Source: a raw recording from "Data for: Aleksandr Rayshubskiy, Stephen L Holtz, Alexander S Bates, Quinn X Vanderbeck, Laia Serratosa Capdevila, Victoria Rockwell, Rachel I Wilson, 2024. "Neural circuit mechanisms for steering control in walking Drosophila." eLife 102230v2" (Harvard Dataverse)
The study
The paper concerns neural circuits for steering in walking Drosophila. This part of the deposit is volumetric two-photon imaging of the central complex: 177 trials of 60.5 s from four experimental and four control flies. Pump puffs (presumably ATP) were apparently meant to activate P-EN1 neurons through the ATP-gated channel P2X2; controls apparently lack the P-EN1 driver.

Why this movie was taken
It is one trial of many (experimental fly 23, trial 5), not chosen for what it shows, so it may be uneventful. Genotype is inferred from a file label: GCaMP6f in E-PG compass neurons (60D05), P2X2 in P-EN1. The living fly is inferred to be tethered on a ball; walking is not shown. Top: green, inferred GCaMP6f; magenta, red detector, source unknown. Bottom: green dF/F of the same field, black-red-yellow-white for 0 to 1.8; F is each pixel's 20th percentile. Inferred puffs at 15.4 and 47.4 s; substance, dose and site unrecorded. 250 frames, 0.2421 s each. Each frame averages 3 volumes of 16 planes (nominal step 5 µm), so depths overlap. Smoothed; no motion correction, so brain movement can change dF/F. Neuropil not named (possibly the ellipsoid body); orientation and scale unknown.

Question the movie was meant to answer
Does the calcium signal in the imaged neurons vary during the trial, where and when, and is any change related in time to the puffs?

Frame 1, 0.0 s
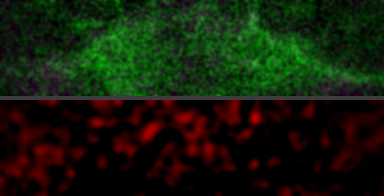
The neurons imaged here are probably E-PG compass cells, whose calcium GCaMP6f reports. In other work, each E-PG cell has dendrites in one wedge of the ellipsoid body and sends its axon to the protocerebral bridge and gall. Local excitation and broad inhibition confine activity to one "bump" that tracks the fly's heading. P-EN1 cells receive E-PG input in the bridge, combine it with turning signals, and project back to the ellipsoid body offset by about one wedge, so unequal left and right P-EN1 drive rotates the bump. Flies lack native P2X2, so ATP should depolarize only the cells made to express it. The puffs at 15.4 and 47.4 s probably test whether driving P-EN1 moves or reshapes E-PG activity.

Before any puff, the E-PG population shows no clear bump. GCaMP6f fills a broad neuropil, denser in two flanking regions, with a thin process-like extension at one side; this resting brightness reflects indicator and arbor density as well as calcium. The dF/F is low and broken into scattered patches, as common beyond the neuropil as within it, so most is probably photon noise over dim baselines. A weak bump could still be hidden, since overlapping depths can blend opposite sides of a ring.

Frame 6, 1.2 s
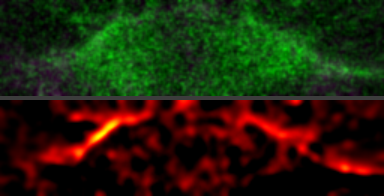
The E-PG population still shows no convincing calcium change; more likely the brain has shifted slightly. The dF/F rises in narrow strips along both outer borders of the neuropil and along the side process, while most of the interior stays low and patchy. Heading activity should instead fill a wedge of arbor and leave other wedges quieter. A small displacement carries GCaMP6f-filled arbor over pixels that are usually dim, so dF/F jumps at edges without any neuron firing more.

The timing fits: border strips appear by 0.2 s, weaken by 0.7 s, then return strongest at 1.2 s on both flanks and the process together. In other tethered-fly preparations, walking, proboscis movements and muscles pulling on the brain cause such shifts; which acts here is unknown. Real calcium entry in edge arbors is not excluded. The first inferred puff is still 14 s away, so P2X2 cannot explain this, and later edge signals need the same caution.

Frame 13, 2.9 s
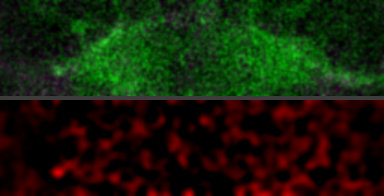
The brain has most likely settled back toward its usual position, and the E-PG neurons still show no heading-like bump. The edge signal stays strong through 1.9 s, drops sharply on both flanks and along the side process by 2.4 s, and is nearly gone at 2.9 s. GCaMP6f decay could also be this fast, so speed alone does not settle the cause.

The anatomy is more telling: the labelled process and a small bright spot outside the opposite flank have moved the same way since 1.2 s. The dark band that lay alongside the process in dF/F has filled in as its bright strip faded, as expected when arbor moves off one set of pixels and onto another. This strengthens the earlier motion reading, although a small calcium change could be mixed in. The remaining dF/F is patchy inside and outside the neuropil, giving a quiet reference well before the first inferred puff.

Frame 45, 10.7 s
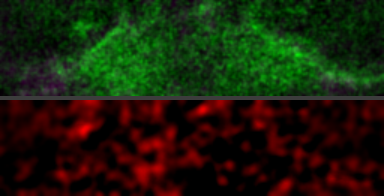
The E-PG population probably produced a brief, spontaneous calcium rise in part of one flank, the best candidate so far for heading-type activity. By 5.6 s, GCaMP6f brightens across a connected patch deep inside the flank opposite the side process, strongest where the neuropil meets the edge of the field, while the other flank stays patchy. It holds at a dF/F of about 0.4 until 6.5 s, leaves only a weaker trace at 6.8 s, and has broken up by 8.0-9.5 s. A rise of similar strength comes first, at 3.4-4.1 s, along the field's edge between the midline and the flank beside the process. The bump could have moved between the two sites, but both are quiet for about half a second, so a continuous path is not shown.

Unlike the earlier edge strips, these changes fill arbor interior at one place at a time, as local excitation with broad inhibition would predict. The brain has moved little since 2.9 s, although the side process and the small spots outside the flank still flicker in dF/F and a change in depth is not excluded. At 10.7 s the scattered patches show no clear bump. Everything here precedes the first inferred puff, so later one-sided rises need not be puff-driven.

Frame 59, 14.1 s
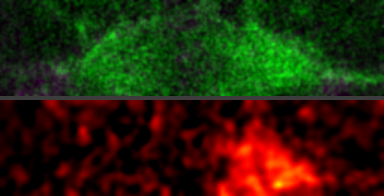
The E-PG population produces the trial's clearest calcium rise so far, and it starts before the first inferred puff. By 14.1 s GCaMP6f brightens throughout the flank next to the side process, with dF/F mostly above 0.6 and near 1.2 at its peak, from arbor that was quiet at 13.6 s. The borders and the side process do not light up with it, as they did when edge strips returned at 11.9 s and faded by 12.9 s, so brain movement is a poor explanation.

At 13.6 s a weaker rise occupied the deep part of the opposite flank, and that flank is now low. A bump moving or jumping between wedges, with broad inhibition silencing the old site, would fit. A turn could drive this, but walking is not shown, and depth overlap hides the path. Starting at least 1.3 s before the inferred puff, the rise is probably spontaneous, unless that puff time is wrong.

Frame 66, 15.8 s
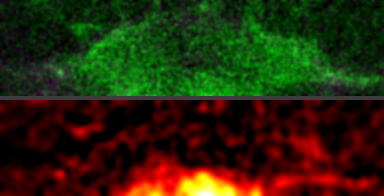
The E-PG bump appears to move, leaving the flank beside the side process and reappearing near the midline just after the inferred 15.4 s puff. GCaMP6f in that flank peaks around 14.6 s, with dF/F well above 1.2, but is already weaker at 15.1 s, so its decline starts before the puff. At 15.6 s, as the flank fades, two small rises emerge deep in the neuropil at the edge of the field. By 15.8 s they have become a strong midline patch, near the top of the dF/F scale, and the flank is quiet.

The timing fits ATP-driven P-EN1 cells exciting new E-PG wedges, with inhibition silencing the old site. In other work, activating P-EN cells in dissected brains excites E-PG cells (PMC5440168). A spontaneous shift is also plausible, given the earlier jump. The side process is only weakly raised, and the brain lies slightly toward the cut edge of the neuropil, the wrong direction to carry in unseen arbor, so this strong interior rise is probably real calcium. Because it lies at the edge of the field, its centre may be outside the view.

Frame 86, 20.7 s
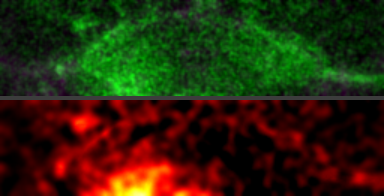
The E-PG population lets its midline activity weaken, then shifts it into the deep part of the flank opposite the side process. The midline patch peaks around 16.5 s, about 1.1 s after the inferred puff, with its core at the top of the dF/F scale. It has halved by 17.5 s but does not vanish: a weak patch of about 0.4-0.5 lingers at the edge of the field through 19.6 s. At 19.9 s the raised arbor spans the midline and the opposite flank together, and by 20.7 s that flank is strongest, near 0.8, in GCaMP6f as well as dF/F, while the midline is low.

The overlap at 19.9 s fits a bump sliding between neighbouring wedges as the brief P-EN1 drive wears off, or as the fly turns. However, this flank was also active before the puff, and the shift comes more than 4 s after it, so it may be ordinary heading dynamics. Part of the bump may lie outside the field throughout. A thin border strip at 16.5 s and the flickering outer spot suggest slight brain movement, which cannot easily explain these broad interior rises.

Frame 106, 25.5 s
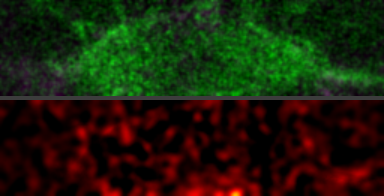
The E-PG population holds its calcium rise in the flank opposite the side process for about 3 s, then lets it fade and leaves a weak trace back toward the midline. A dip around 21.4-21.9 s is largely brain movement: dF/F strips trace both outer borders and the side process together. As the brain returns, the deep flank signal recovers and reaches its strongest, with regional dF/F near 0.95, at 22.7-22.9 s, in GCaMP6f as well. It falls by more than half by 23.3 s and is gone from the flank by 25.5 s. From about 24.3 s a weaker patch of 0.3-0.4 persists near the midline at the field's edge, even in samples when the brain has hardly moved, so it is probably weak E-PG activity or the fringe of a bump centred outside the field.

The fade suggests that E-PG drive declined and partly moved to neighbouring wedges, rather than a single jolt of the brain. In other work, bump amplitude varies with how fast a fly turns (PMC5440168), so slower turning could weaken it, but walking is not shown. This decline comes 7-10 s after the inferred puff, so a direct P-EN1 effect is unlikely.

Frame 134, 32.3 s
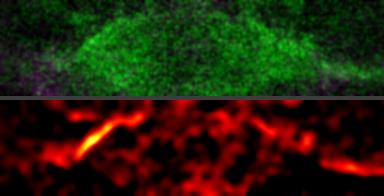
The E-PG population carries only weak activity near the midline at first, then shows no sustained bump in view, and the main change is renewed brain movement. The modest midline rise at the edge of the field is already present at 25.8-26.0 s, with little brain shift, so it is probably real calcium or the fringe of a bump outside the field. It broadens by 26.7 s, when a border strip appears and movement may add to it, and is gone by 27.7 s.

That strip fades by 28.9 s, then returns at 30.1 s and strengthens through 32.3 s along the flank opposite the side process. Weaker strips follow the other flank and the side process, which has itself shifted slightly since 25.5 s, while both flank interiors stay patchy or low. Heading activity should fill wedges rather than trace borders, although some edge calcium is not excluded. A faint midline patch at 32.3 s is too diffuse to call a bump and appears as the brain is displaced away from the field's edge, which could carry it into view. Lying 10-17 s after the inferred puff and well before the next, this quiet stretch shows no evident lasting P-EN1 effect.

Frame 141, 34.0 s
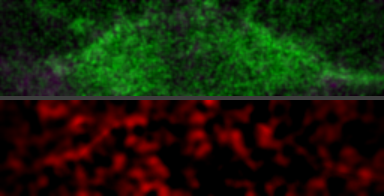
The brain has most likely settled back, leaving the E-PG population without a visible bump. Strips along both flank borders and the side process stay strong through 33.0 s, weaken together by 33.5 s, and are nearly gone at 34.0 s. The process itself has moved back toward the field's deep edge, and the dark dF/F band beside it has filled with ordinary patchy signal. One displacement and return explains all of these changes more simply than E-PG cells on both sides gaining and losing calcium in step, though some real edge calcium is not excluded.

The faint midline patch persists through 33.0 s and then fades with the strips. The same shift probably carried arbor from beyond the field's edge into view, although a weak bump fringe remains possible. At 34.0 s the interior is low and scattered, with only a slight, unconvincing excess deep in the flank opposite the process. This is another quiet reference, about 13 s before the second inferred puff.

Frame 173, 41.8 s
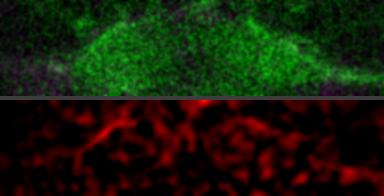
The E-PG population probably carries a weak, spontaneous bump that drifts along the deep edge of the field before fading. At 34.2 s, one sample after the quiet reference, dF/F jumps to about 0.5 deep in the flank opposite the side process, then declines through 35.2 s. The rise lies mainly near the midline by 36.2 s, spreads back toward that flank around 36.9 s, and lingers weakly near the midline through 38 s. By 40.6 s a fainter patch sits between the midline and the flank beside the process. This roughly ordered shift is what a ring network would produce as excitation passes between neighbouring wedges, perhaps during a turn. It runs from the opposite flank toward the flank beside the process, against the direction seen after the first puff. The signal is modest and may be only the fringe of activity outside the field.

Brain movement complicates the later path: at 39.1-39.6 s strips flare along the flank borders and the process together, and a midline patch flares with them, so part of that patch may be arbor carried into view. The strips vanish by 40.6 s and partly return at 41.8 s, when the deep rise is gone. Ending over 5 s before the second inferred puff, this drift needs no P-EN1 activation.

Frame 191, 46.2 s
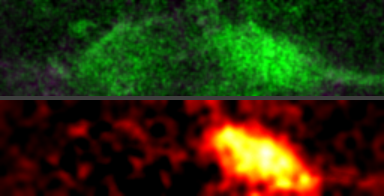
The E-PG population abruptly builds the strongest calcium rise so far, in the flank beside the side process. That flank is quiet at 44.7 s, shows a modest patchy rise at 45.4 s, and by 46.2 s is filled with dF/F near the top of the scale. GCaMP6f itself brightens there, while the opposite flank stays low. The side process and the opposite border do not flare with it, so brain movement cannot explain it. Strong local excitation with inhibition elsewhere would fit.

The main rise begins about 1.4 s before the inferred 47.4 s puff and repeats the 14.1 s event: same flank, similar lead, and about the same 32 s spacing as the puffs. At the recorded times ATP cannot have started either rise. The same flank can also activate without a puff, as it does several seconds from any puff in another trial of this fly. The match may therefore be chance, or the puffs may have been timed to activity at this position; in a trial from another fly of this genotype, all five puffs arrive while activity sits on the same side of the neuropil. Either way, the flank rise is more likely to precede the stimulus than to be caused by it.

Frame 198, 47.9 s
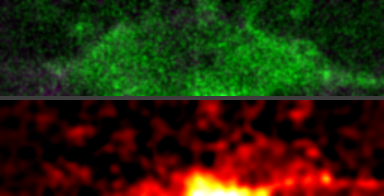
The E-PG population shifts its activity from the flank beside the side process to the deep midline, closely repeating the sequence around the first puff. The flank's dF/F saturates the scale at 46.4-46.7 s and fades through 47.6 s, so its drive drops before the inferred 47.4 s puff. A faint midline rise at 47.6 s is saturating at the field's edge by 47.9 s, with brighter GCaMP6f there, while the flank is now low.

Both times the midline lights up within 0.5 s of the inferred puff, and at no other time so far has it reached this level. Random timing would rarely place both puffs just before such rises, so the midline phase is the better candidate for a response: P-EN1 drive could excite these wedges and push the bump around the ring, with inhibition quieting the old ones. The flank phase starts before the recorded puff and is better read as the activity the puff arrived on. A caution remains: if puffs were timed to flank activity, a bump already leaving that flank could also reach the midline on its own. The side process also brightens from 46.4 s, through either calcium or slight movement.

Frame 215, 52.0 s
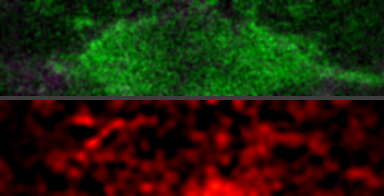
The E-PG population holds its deep-midline activity for about 2 s, then lets it decline, as would be expected if a brief P-EN1 drive ended and inhibition or network decay took over. From 47.9 s the saturated dF/F core widens toward the flank beside the side process by 48.6 s, with GCaMP6f brightening too, and remains strong at 49.3 s. It drops to under a third of its peak by 50.3 s, but then rebounds: at 50.8-51.0 s the midline nearly doubles to about 0.8, and activity spreads back into the flank beside the process, in GCaMP6f as well. A modest patch is left by 52.0 s. The brain barely moves during the rebound, so it is probably a second, weaker E-PG rise that the network produced more than 3 s after the inferred puff.

The main response is broader than the first midline response and fades over a similar few seconds, which supports stimulus locking without proving that ATP was the cause. A bright rim on the flank's border at 48.6 s, fading by 50.1 s, could be edge-arbor calcium, but the border also bulges outward, so local brain movement probably contributes. By 52.0 s the opposite flank shows a thin border strip and only faint interior signal.

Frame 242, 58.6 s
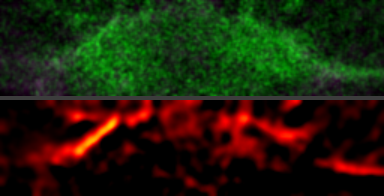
The E-PG population lets the last midline activity disappear, shows a weak rise in the flank opposite the side process, and then carries no clear bump. The midline patch is gone by 53.0 s. The opposite flank's interior then rises to a dF/F of about 0.4 at 53.7 s and 0.35 at 54.7 s, with GCaMP6f brighter there too, before fading by 55.7 s. The opposite-flank rise that followed the first puff therefore recurs, less than half as strong and 6-7 s after the second puff. The bump may have passed from midline to opposite flank after both puffs, but this flank has also activated well away from any puff, so the late phase need not be puff-driven. A thin rise deep in the flank beside the process at 53.0 s is probably movement, because the process then lies nearer the field's deep edge.

Both flanks are quiet by 56.4-57.3 s. The brain then jumps sideways at about 57.6 s, and by 58.6 s it has shifted away from the deep edge: the process has moved that way, and strips trace both flank borders and the process, reaching about 1.2 opposite it, while the deep interior is unusually low. Some edge calcium is not excluded, but at about 11 s after the inferred puff, a direct P-EN1 effect is unlikely.

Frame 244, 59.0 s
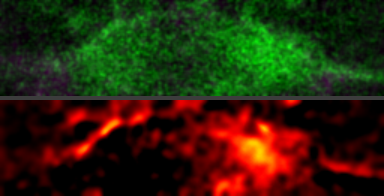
The E-PG population switches on a strong calcium rise in the flank beside the side process, this time with no inferred puff nearby. That flank holds only weak patches through 58.8 s, then within one sample dF/F fills its interior, reaching about 1.1, with a smaller patch at the deep edge. GCaMP6f brightens there too, while the opposite flank's interior is low, as local excitation with inhibition elsewhere would predict.

The brain is still moving: the opposite border strip peaks at 58.8 s and thins by 59.0 s, and the process remains bright. Movement may distort the shape, but a partial return should not fill one flank's interior so strongly.

Coming 11.6 s after the second inferred puff, the rise is probably spontaneous, perhaps driven by a turn. The same flank can evidently activate off the 32 s spacing, which supports reading the flank rises before both puffs as ordinary activity rather than responses. Averaged over the flank, it is less than half as strong as the peaks before either puff. The midline responses just after both puffs remain the better candidates for a P-EN1 effect.

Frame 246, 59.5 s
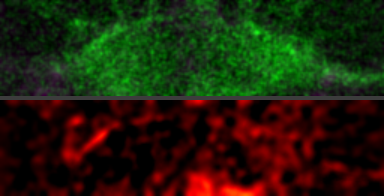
The E-PG population quickly loses its calcium rise in the flank beside the side process, while weaker activity remains along the deep edge toward the midline. That flank's dF/F falls from about 1.1 to roughly 0.6 by 59.3 s and is patchy by 59.5 s, with GCaMP6f dimming too. The patch already present at the field's edge at 59.0 s spreads toward the midline, with two spots near 0.8-1.0, but averaged over the midline arbor it hardly strengthens, staying around 0.4-0.5. A bump creeping toward neighbouring wedges would fit, but so would a bump that simply shrank and left its edge-of-field part behind.

The brain is also settling: the opposite border strip and the process fade, and that flank's dark interior refills with ordinary patchy signal. A return could restore baseline and hasten the flank's apparent fall, but less easily hold the midline edge well above it.

This resembles the flank-to-midline sequence around both puffs only in part. There the midline rose about three- to fivefold as the flank fell, reaching 1.5 or more; here, 12 s after the last puff, no such surge follows. The comparison suggests that losing flank activity is not enough to produce the strong midline rise, which is consistent with the puffs triggering or strengthening it, although one unpuffed case is little evidence.

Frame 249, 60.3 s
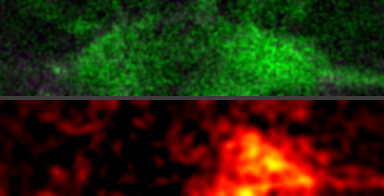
The E-PG population reactivates the flank beside the side process, somewhat more strongly and broadly than at 59.0 s. The deep-edge activity near the midline persists at 59.8 s, then shrinks to a patch nearer that flank at 60.0 s, while the flank shows only a faint rise. By 60.3 s the flank's interior is filled with dF/F of about 0.7-1.3, and GCaMP6f brightens there while the opposite flank dims. A bump passing back to neighbouring wedges, sharpened by local excitation and broad inhibition, would fit, perhaps during a turn reversal.

The opposite border strip has faded and the side process is only weakly raised, so movement is a poor explanation for most of this rise.

At 12.9 s after the last inferred puff, it is probably spontaneous. It is already stronger than the first-puff flank rise was at 14.1 s, though about half that event's peak at 14.6 s, so this location alone does not mark a rise as puff-driven. The midline responses after both puffs remain suggestive, but this trial alone cannot attribute them to P-EN1 activation.

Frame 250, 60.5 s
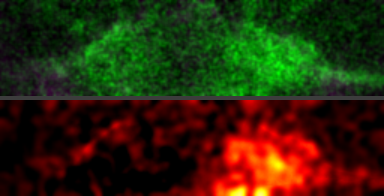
The E-PG population keeps its bump in the flank beside the side process as the trial ends. GCaMP6f stays bright through that flank, with dF/F mostly 0.6-1.3, while the opposite interior remains low, as local excitation with broad inhibition would predict. One sample later is too soon to prove continued firing, because calcium and GCaMP6f can outlast spikes by this long. Two patches at the deep edge, on the flank's midline side, now rival or exceed its core, so activity may be spreading to neighbouring wedges.

A thin strip returns along the opposite border and the process shifts slightly away from the deep edge, so renewed brain movement probably causes some reshaping.

Across the trial, E-PG calcium rises and relocates repeatedly, with and without a nearby puff. The flank beside the process activates before both puffs and again here without one, so it needs no P-EN1 drive. The deep midline exceeds a regional dF/F of 1 only after the two inferred puffs, starting within 0.5 s each time, which favours a response. Two puffs cannot establish that P-EN1 caused it, particularly if the puffs were timed to flank activity; many puffs, matched controls and walking data are needed.

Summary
The imaged neurons are probably E-PG compass cells. In other work, local excitation and broad inhibition hold their calcium in one bump, and P-EN input shifts it around the ellipsoid body (PMC5440168). Here E-PG activity is intermittent, and the bump, if that is what it is, often fades or leaves the field. Weak rises lie between the midline and the flank beside the side process at 3.4-4.1 s, then in the opposite flank at 5.6 s. The flank beside the process brightens at 14.1-14.6 s, then a strong rise at the deep midline, where the field cuts the neuropil, replaces it at 15.8-16.5 s. That patch weakens but lingers until activity moves into the opposite flank at about 20-23 s. A weak midline trace, a quiet stretch and a weak drift from the opposite flank to the midline and beyond (34-41 s) follow. The flank-to-midline sequence returns more strongly at 46.2-49.3 s, rebounds at 50.8-51.0 s, and is followed by a weak opposite-flank rise at 53.7-54.7 s. Without a nearby puff, the flank beside the process activates at 59.0 s and again at 60.3-60.5 s, with only moderate midline signal between. Brain movement explains most edge strips, as at 1.2, 32-33 and 58.6 s.

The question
The movie answers this partly. It clearly shows calcium varying: both flank interiors and the deep midline brighten at different times, against quiet references such as 34.0 s, while the brain's position does not predict the strong interior rises. The strong midline rises begin within 0.5 s of both inferred puffs, and the midline reaches that level at no other time. In another trial of this fly, the midline also rises after three of four puffs, once strongly within half a second; two control trials show large rises with no detectable relation to puffs. This makes a P-EN1-driven response likelier than chance, though not proven. The flank rises begin about 1.5 s before the puffs, so at the recorded times they are not responses. Two puffs with inferred times, uncorrected movement and depth overlap limit this trial. More puffs at varied bump positions, matched controls, verified valve times and walking data are needed.

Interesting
1. Both puffs arrive while the same flank is active or fading. In one trial from another fly of this genotype, all five puffs arrive with activity on one side, and it moves away within about a second. The puffs may have been timed to bump position, or this may be a coincidence. I favour the former, with moderate confidence. The trigger log would settle it.

2. Activity moves from flank to midline to opposite flank after both puffs, with the last step weaker the second time, yet drifts the other way at 34-41 s. The puffs could push the bump in one direction, or the fly could have turned alike twice. I cannot choose between these. Ball tracking and a whole-ring view would separate them.

3. The E-PG population often shows no bump in view, as around 34.0 s, and an unpuffed trial of this fly shows no strong rise at all. Its drive may depend on turning or arousal, or the bump may lie outside the field. Brain movement is no simple sign of either: most edge-strip episodes are not followed by a rise in the flank beside the process, and the strongest one, at 46.2 s, has no preceding strip. Imaging the whole ellipsoid body or the protocerebral bridge during tracked walking would decide.

